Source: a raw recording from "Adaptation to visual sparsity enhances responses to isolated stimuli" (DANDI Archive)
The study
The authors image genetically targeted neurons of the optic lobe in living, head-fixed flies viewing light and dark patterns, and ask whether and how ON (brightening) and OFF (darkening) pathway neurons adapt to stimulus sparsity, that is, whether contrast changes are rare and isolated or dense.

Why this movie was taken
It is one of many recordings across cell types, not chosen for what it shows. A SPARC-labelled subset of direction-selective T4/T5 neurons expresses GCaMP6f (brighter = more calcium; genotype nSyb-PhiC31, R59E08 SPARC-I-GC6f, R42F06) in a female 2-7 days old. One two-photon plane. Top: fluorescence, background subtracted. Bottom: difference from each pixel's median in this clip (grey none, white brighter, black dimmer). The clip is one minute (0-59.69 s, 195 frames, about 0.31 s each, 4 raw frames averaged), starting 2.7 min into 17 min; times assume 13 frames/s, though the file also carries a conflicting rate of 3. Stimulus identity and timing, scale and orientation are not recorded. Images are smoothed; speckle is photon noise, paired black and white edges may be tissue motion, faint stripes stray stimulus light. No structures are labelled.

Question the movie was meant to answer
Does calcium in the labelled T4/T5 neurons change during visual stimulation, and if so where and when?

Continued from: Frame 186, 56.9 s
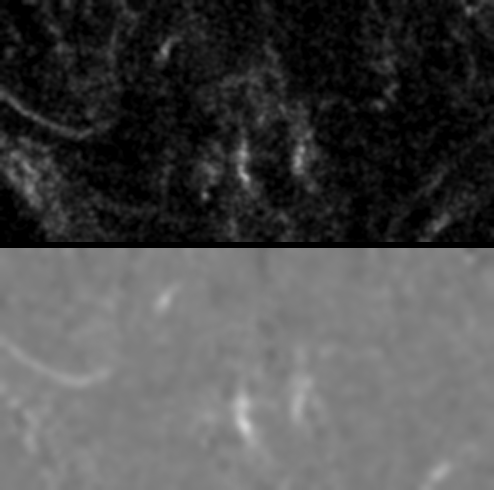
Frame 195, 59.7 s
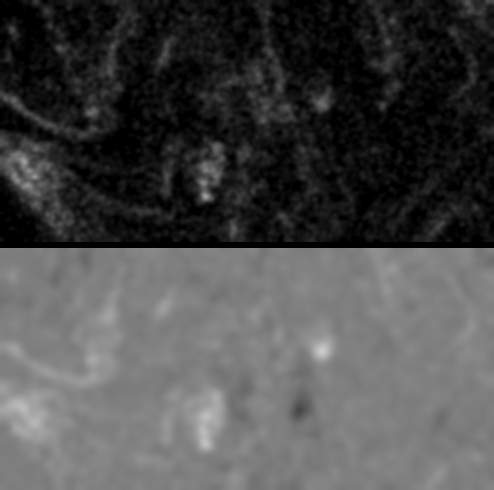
Calcium drive recurs in a bead and branched patch inside the curved process's bend, while changes among the central processes look largely like shifting focus. The bead and patch are bright at 57.2–57.5 s and slightly below their median at 58.5 s, then rise at 58.8 s as their neighbours stay quiet and strengthen by 59.1 s. By 59.4 s they have faded although the adjoining curve is clearer, so a local calcium response is likely, even if stray stimulus light contributes to its stripes.

The elongated process is modestly bright at 57.2 and 59.1 s. The small arbor replaces it at 57.8 and 59.7 s, each time with a brighter thick bundle and a dimmer main swelling in the deeper arbor. That repeated combination suggests tissue moving between focal depths, and it makes the swelling's dips here weak evidence of low calcium.

At 59.7 s a compact bead beside the central arbor reaches its brightest of the clip. It was only faint at 57.8 s in a similar focal state, and had also been active between 53.8 and 56.3 s, so calcium entry probably adds to the shift.

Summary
T4/T5 neurons turn local light or dark changes into direction-selective signals, known from other work. When they depolarise, calcium enters and GCaMP6f brightens, most visibly here in varicosities. Over this minute, calcium drive was sparse and moved among individual labelled processes while most stayed low. A hook-and-loop cell surged four times about a second apart, near 1.5, 2.5–2.8, 3.7 and 4.6 s. A beaded process beside it was weak at 1.5 s and strong in the next three; neither surged again in the clip. The deeper arbor was active at 1.5, 8.0–9.2, 11.4, 12.3–12.9 and 13.5 s. An elongated process peaked at 14.5 and 19.4 s, the small arbor at 16.6 s, and the central neurite stayed raised from 19.7 to 24.0 s. Later responses were weaker and brief: the elongated process at 33.5, 37.5, 53.5 and 55.7 s, the deeper arbor's main swelling at 45.5, 51.4 and 54.8 s, and a bead and patch inside a curved process's bend from 52.0 to 59.1 s. Focus shifts increasingly mixed with these changes.

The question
The movie answers this partly. It shows clearly that calcium changes in labelled T4/T5 processes, and where and when. The best evidence is the beaded process and the hook-and-loop cell, low at 0.0 s, intense at 3.7 s and quiet by 7.1 s. Changes in the deeper arbor (13.5 s) and the elongated process (14.5 and 33.5 s), with the thick bundle near its usual level, add support. The small arbor's changes are weaker evidence because they usually track the thick bundle. It cannot show that visual stimulation caused these changes, nor test ON/OFF tuning, direction selectivity or adaptation, because stimulus timing is missing. Given the conflicting frame rates, true intervals could be about four times longer.

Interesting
1. The beaded process began to rise before the hook-and-loop cell in the last three surges, at 2.2, 3.4 and 4.3 s, and faded first each time. This could mean offset receptive fields or different tuning. I am confident of the order but not its cause. Mapping both cells with moving edges and local flashes, with stimulus times recorded, would test it.

2. The deeper arbor's main swelling is often active yet repeatedly dips. It was low at 0–1.2 and 3.4–4.3 s while other cells were strongly driven during the second dip, but its longest later dip, at 38.2–40.0 s, was shared across the field. Low drive, inhibition from non-preferred motion or defocus could explain this; sideways displacement is too small. My confidence is low. Fast volume imaging with a calcium-insensitive second fluorophore, plus voltage imaging, would separate these.

3. The thin hook reached much the same peak in all four surges and then fell silent, although a fifth was due near 5.6 s. A stimulus that ended explains this more simply than gradual adaptation, which would be expected to shrink successive responses. My confidence is moderate for the steady peaks and low for the cause. Repeating one contrast change at fixed intervals, sparse and dense, with stimulus times recorded, would test it.

